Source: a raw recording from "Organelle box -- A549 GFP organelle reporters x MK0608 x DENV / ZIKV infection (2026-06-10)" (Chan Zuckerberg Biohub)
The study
Live A549 human lung adenocarcinoma cells carry one GFP organelle marker and one mCherry virus reporter. Wells combine MK-0608, a chemical inhibitor of viral genome replication, or its solvent DMSO with no infection or with dengue or Zika virus.

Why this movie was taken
It is one of 16 fields of well D2 (dengue virus plus MK-0608, 30 uM), part of a collection comparing drug and infection arms; with this marker there are also uninfected DMSO, uninfected MK-0608 and dengue DMSO wells. Nobody chose it for what it shows. Top left: GFP-TOMM20 (mitochondrial outer membrane), maximum projection that may not span the cells' depth. Top right: label-free phase, one plane. Bottom left: mCherry pAL40, a dengue infection sensor; from general knowledge, such sensors are anchored in the endoplasmic reticulum and enter the nucleus once the viral protease cuts them. Bottom right: merge, GFP green, mCherry magenta. Spinning-disk confocal, 0.352 µm per pixel, gamma 0.7, fixed contrast; bright parts can saturate. Four frames, 0, 6, 12 and 18 h after the first, which came a few hours after virus addition; virus dose is not given. Cells can move, divide or detach unseen between frames. No bleaching, drift or focus correction.

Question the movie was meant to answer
With virus and MK-0608 present, do the sensor's location and brightness, the mitochondria or the cells change over 18 h, and if so, how?

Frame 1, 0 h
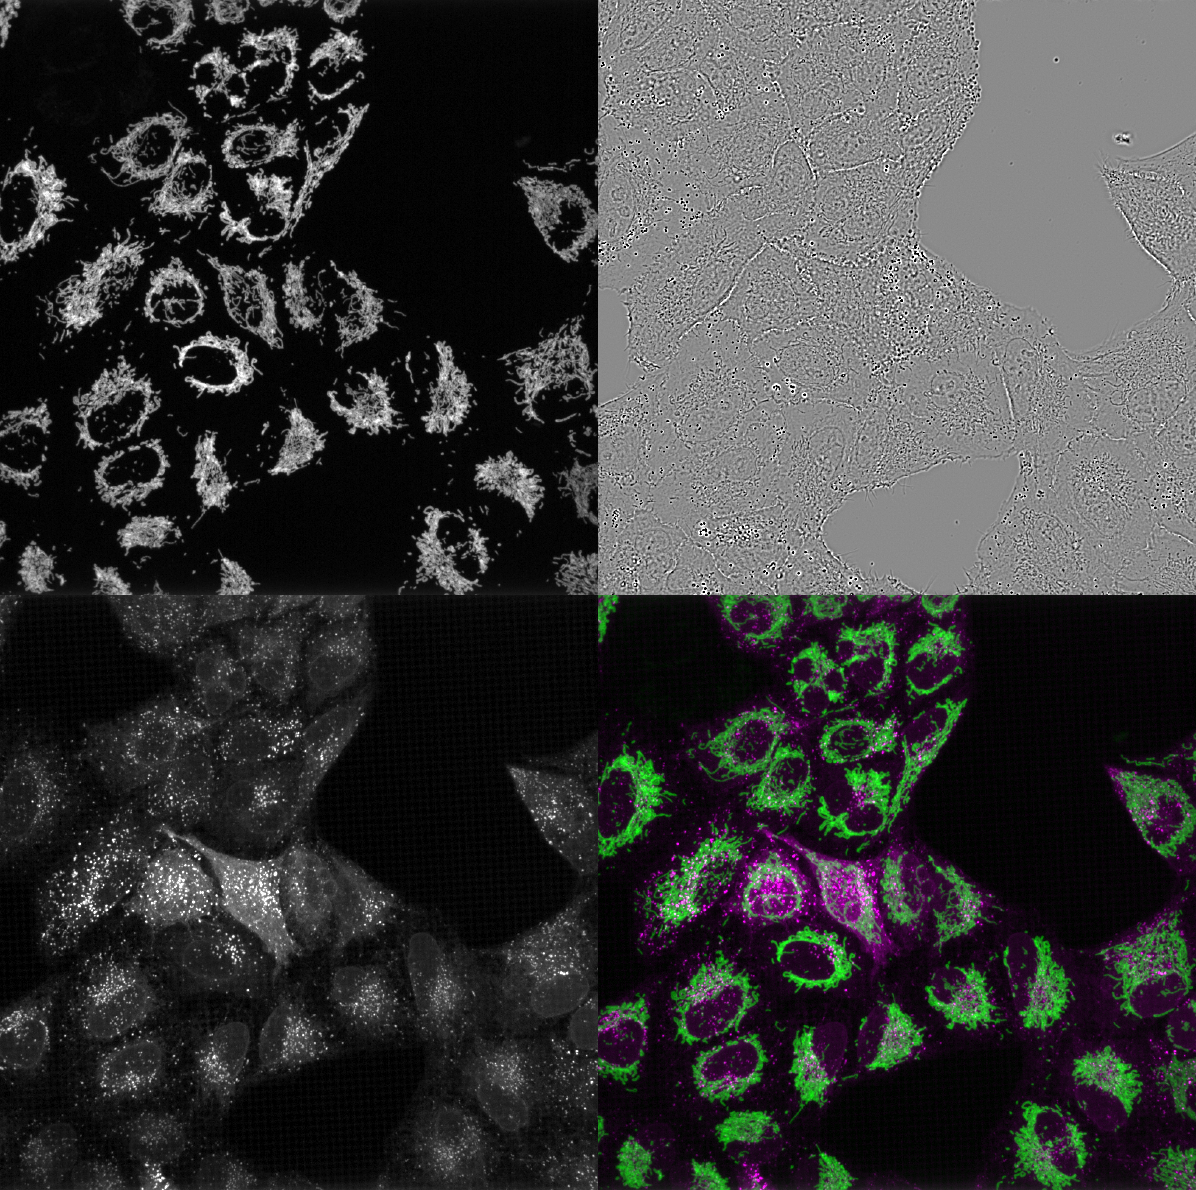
These A549 cells are a test of whether dengue can establish itself when its genome copying is blocked. Normally the incoming positive-strand RNA is translated at the ER, NS2B-NS3 protease cuts the polyprotein, and NS5 polymerase amplifies the genome, producing far more protease. MK-0608, an adenosine analogue, is known to stop RNA synthesis by the polymerase once cells convert it to its triphosphate [PMC4862633]. Translation of the incoming genomes could still make a little protease, so the question is whether enough accumulates to cut the sensor and send mCherry into nuclei.

At this early point the cells look healthy: they lie flat in a joined sheet with open gaps, and none is clearly rounding up. GFP-TOMM20 outlines long, branched mitochondria packed around dark nuclei, with scattered short pieces toward the periphery, so there is no general fragmentation or collapse. Sensor level varies greatly between cells, with one spindle-shaped cell bright throughout and a few cells almost unlabelled. Most carry perinuclear puncta over a dim cytoplasmic haze rather than a clear ER network; the puncta are possibly mCherry held in lysosomes or aggregates. Several nuclei are faintly visible with a brighter rim, including near the lower gap. Uninfected wells, with or without MK-0608, show the same puncta and faint, rimmed nuclei, so this is the sensor's baseline (probably uncut sensor in the nuclear envelope plus slight leakage), not evidence of cleavage. A few nuclei are already lobed, as some are in the uninfected wells.

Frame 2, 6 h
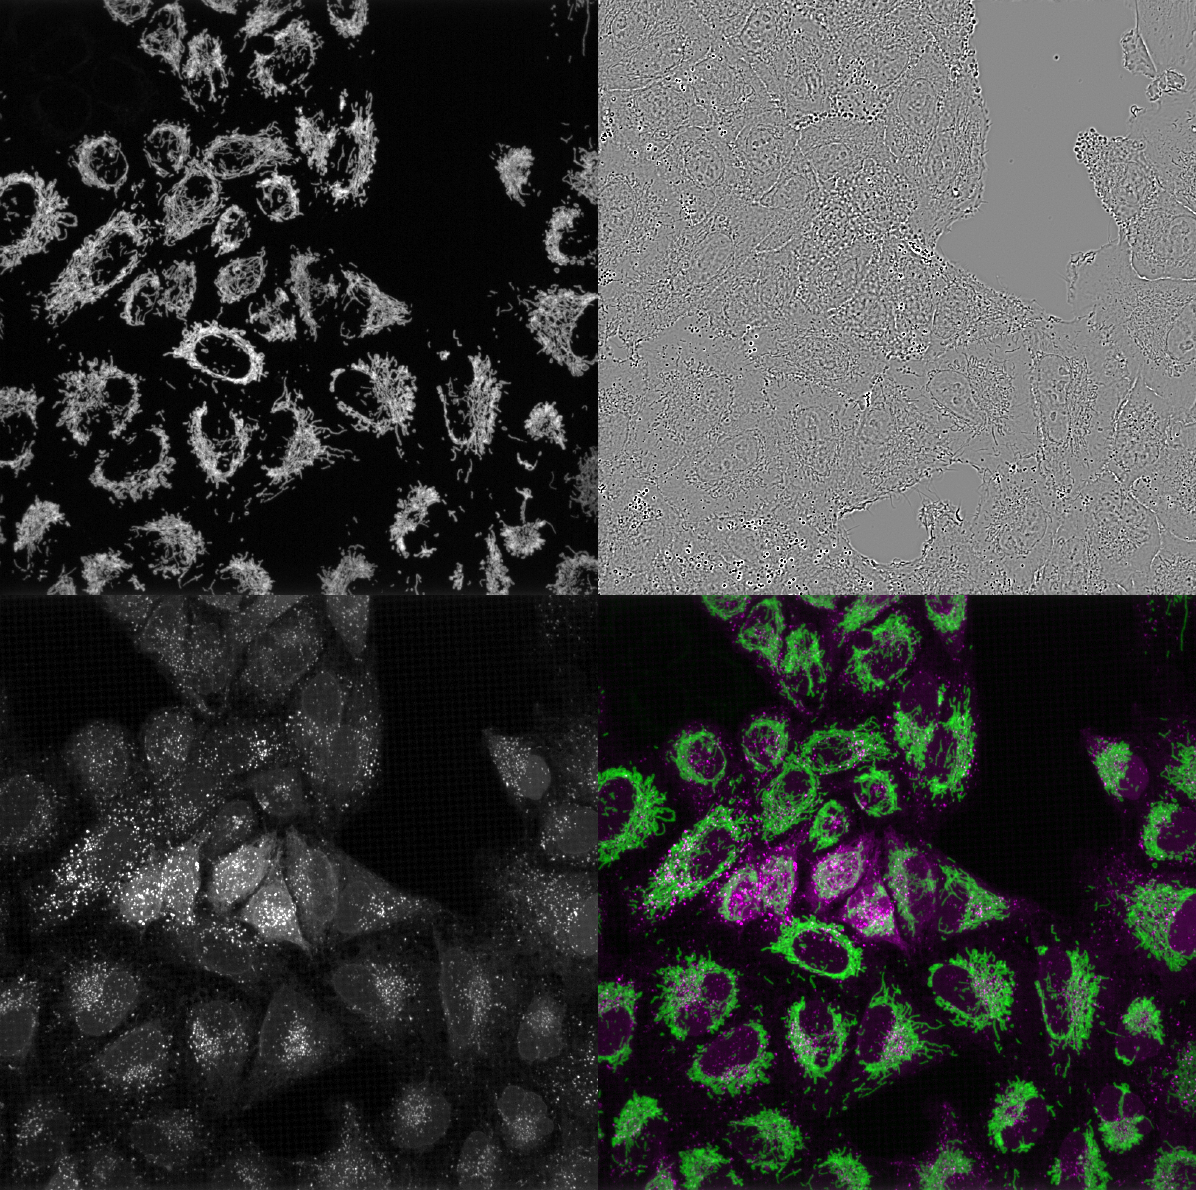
The cells keep growing and moving while protease activity stays below what the sensor can clearly report, and the drug is the probable reason. In the dengue well without drug, one field imaged at this same time already has about 17 nuclei at least four times brighter than their surroundings, whereas here practically none is, so too little virus or too little time alone is a poor explanation. The sheet spreads into both gaps, shrinking the lower one. Where the bright spindle cell lay there are now two smaller sensor-bright cells, and the puncta-rich cell beside it also appears to have become two. Both are probably divisions between frames, with daughters inheriting the sensor, so the drug is not stopping the cells from cycling.

A few cells at the right-hand gap edge now have smoothly filled nuclei, but only about as bright as their own perinuclear cytoplasm; these may be the first to cut some sensor. Most other nuclei, including those near the lower gap, are still no brighter than nearby cytoplasm, as in uninfected wells, and puncta remain perinuclear. TOMM20 still marks long, branched mitochondria, often gathered on one side of the nucleus, with no widespread fragmentation or collapse.

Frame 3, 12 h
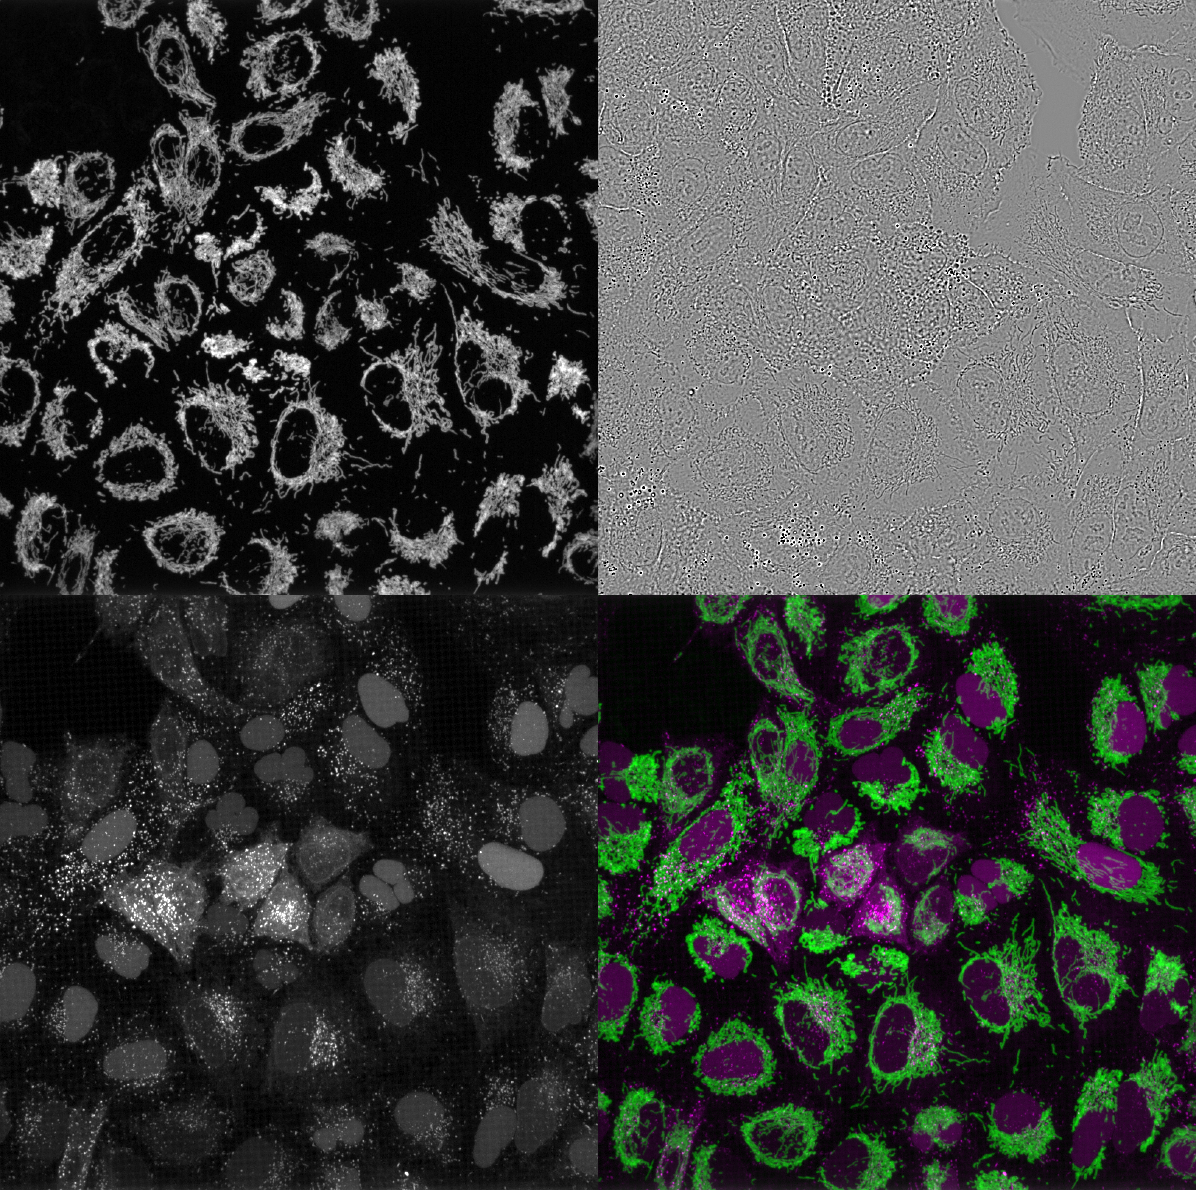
Viral protease is now probably cutting the sensor in many cells. Smooth mCherry fills their nuclei well above a dimmed cytoplasm, most strongly along the narrowing upper gap, while puncta stay outside; about 18 nuclei are at least four times brighter than their surroundings, against practically none at 6 h. That contrast fits release from the ER and nuclear import better than leakage or focus shift. Uninfected cells given MK-0608 show no such nuclei at this time, so the drug alone does not cause it. The state resembles the untreated dengue well six hours earlier, as expected if MK-0608 slows protease build-up without preventing it: some genome copying may escape, or protease translated from incoming genomes may have accumulated. The response is uneven: the central sensor-bright cells keep mCherry largely in their cytoplasm.

Several positive nuclei are lobed or look divided into pieces, many around the bright cluster but others at the left, right and lower edges. Filled nuclei make their outlines easier to see, and some lobed nuclei also occur in uninfected cells, so how many are new is uncertain. Some of these cells hold compact clumps of mitochondria, which uninfected cells also show, and most TOMM20 networks remain long and branched. The sheet has closed the lower gap without widespread rounding, so nuclear sensor appears without general cell collapse.

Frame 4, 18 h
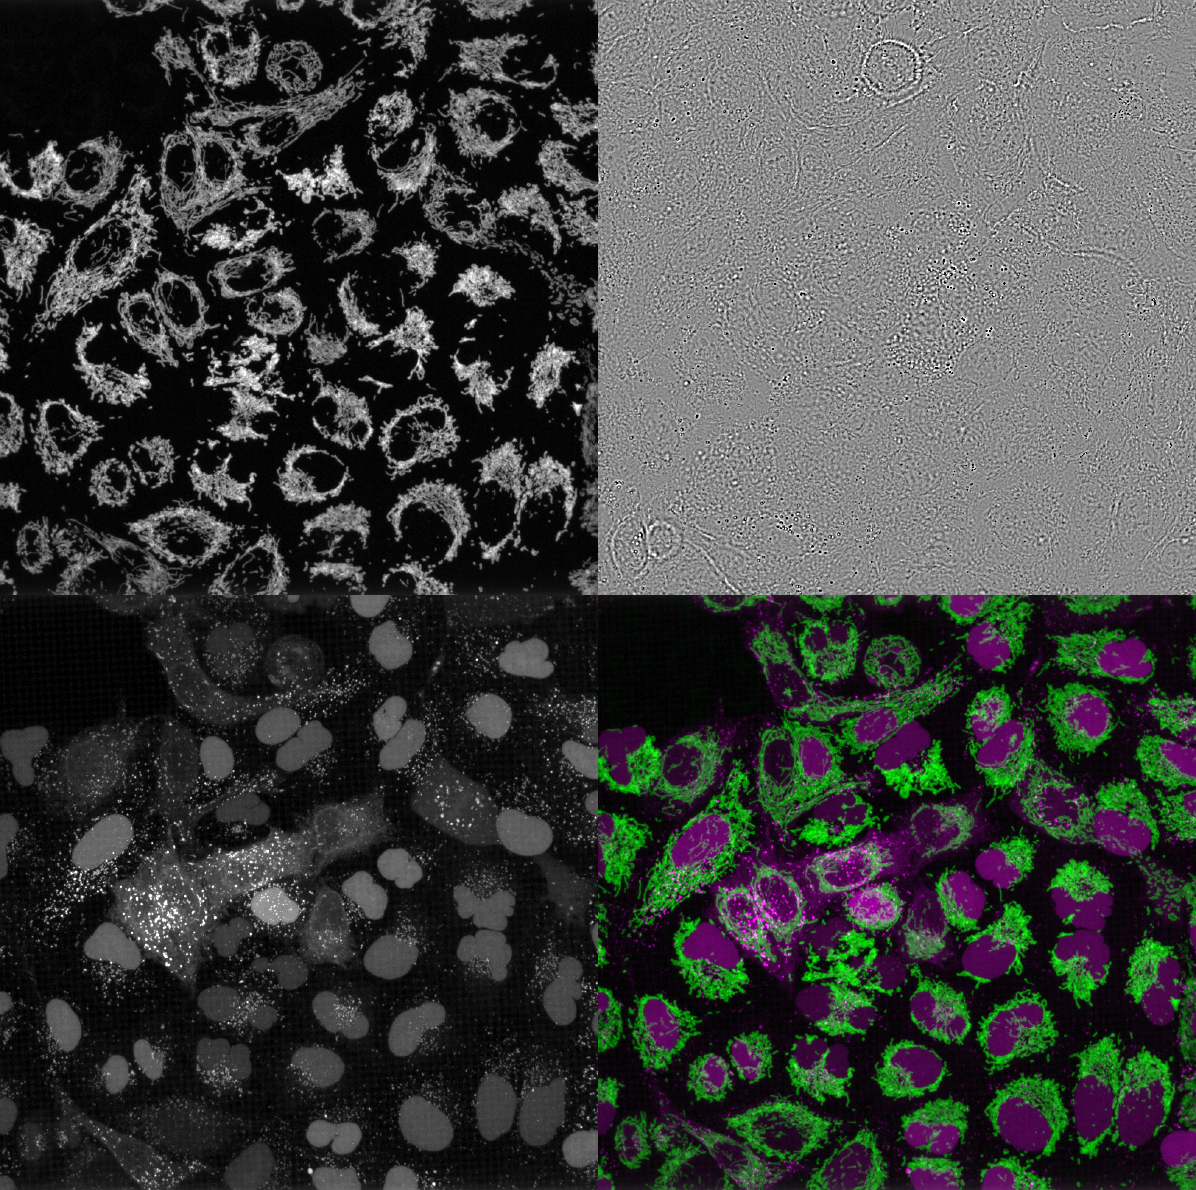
Sensor cleavage has probably spread to most cells. Smooth mCherry fills many more nuclei than at 12 h (about 38, against 18, are at least four times brighter than their surroundings) and the cytoplasm around them is darker. One bright nucleus now lies in the central cluster, while its puncta-rich neighbours still hold the sensor in their cytoplasm. A few cells elsewhere, at the upper edge, to the right and at the lower left, also lack bright nuclei, so the response stays uneven. Uninfected MK-0608 wells still have no such nuclei, which ties the signal to infection. The count has caught up with the untreated dengue field, but nuclei here are dimmer (roughly 0.6 of its median), so MK-0608 probably delays and weakens protease build-up rather than abolishing it.

Lobed or divided nuclei, already scattered at 12 h, are now plainer across the right and lower sheet. The untreated dengue well has at least as many, so the drug is not needed for them. ER remodelling bends nuclei beside the viral compartment in Zika-infected cells [PMC8699624]; faulty mitosis remains possible. TOMM20 forms compact perinuclear networks in many nuclear-positive cells and long tubules in several low-nuclear-sensor cells, but both forms are also common in uninfected wells, so no mitochondrial effect of infection is shown. The sheet has closed the upper gap. A few cells have round outlines, perhaps in division, as seen in an uninfected well, without widespread detachment.

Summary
Dengue protease, made when viral RNA is translated at the ER, should cut the sensor and release mCherry to enter nuclei. MK-0608 should limit protease by stopping genome copying, once cells convert it to its triphosphate [PMC4862633]. At 0 h, A549 cells held mCherry mainly in perinuclear puncta and cytoplasmic haze with faint, rimmed nuclei, exactly as uninfected cells do, and TOMM20 marked branched mitochondria. At 6 h almost nothing had changed, apart from a few smoothly filled nuclei at the gap edge. By 12 h about 18 nuclei, and by 18 h about 38, were at least four times brighter than their surroundings while the cytoplasm dimmed, so cleavage probably accumulated between 6 and 18 h despite the drug. A central sensor-bright group largely kept mCherry in its cytoplasm. Lobed nuclei, a few present from the start, were conspicuous by 12 h and widespread by 18 h. Cells meanwhile spread, became more numerous in the field and closed both gaps; a few were round at 18 h, without widespread detachment.

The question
The sensor's location changes: nuclear mCherry is at baseline at 0 h, doubtful at 6 h, clear in many cells at 12 h and in most at 18 h. Three uninfected fields, two with MK-0608 and one with DMSO, have no such nuclei at any time, so neither the drug nor imaging alone produces them. The untreated dengue field reaches about 17 bright nuclei by 6 h and 38 by 12 h, roughly six hours ahead, and its nuclei at 18 h are brighter (the drug field's median is about 0.6 of it). A second drug field behaves like this one. MK-0608 therefore probably delays and weakens protease build-up without preventing it, although each arm is a single well with one or two fields examined. Incomplete block of copying is likely but unproven, because protease from incoming genomes could contribute. The rise in nuclear brightness while cytoplasm dims fits relocation: total mCherry in the field rises by about a quarter, no faster than TOMM20 signal as cells fill it. Mitochondria show no clear infection effect; compact and long networks are common in uninfected wells too. The sheet becomes confluent.

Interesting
1. Lobed nuclei are frequent among nuclear-positive cells (12 and 18 h) and at least as frequent in untreated dengue, so the drug is not required. Some occur in uninfected cells, and mCherry filling makes shapes easier to see, so an increase is likely but not proven. Viral ER compartments bend nuclei in Zika infection, though they mature more slowly with dengue, by 48 h [PMC8699624]; division might also fail. Imaging every few minutes with DNA, lamin and dsRNA labels, in all four arms, would distinguish these.

2. The sensor-bright group largely resists relocation, although one nucleus there is very bright at 18 h. Excess sensor could outcompete the protease, or these possibly related cells could be less infected. I favour neither. Untreated dengue also leaves a few cytoplasmic cells at 18 h, so resistance is not only a drug effect. NS3 or viral RNA staining against sensor level, plus lineage tracking, would test this.

3. Puncta stay outside nuclei even in strongly positive cells, and uninfected cells carry them too, so infection does not make them. They may be mCherry in lysosomes, where its fluorescence is known to persist [PMC3931630], or aggregates unavailable to protease. Their persistence is clear, their identity a guess. LAMP1 co-labelling and a protease-resistant sensor would help.

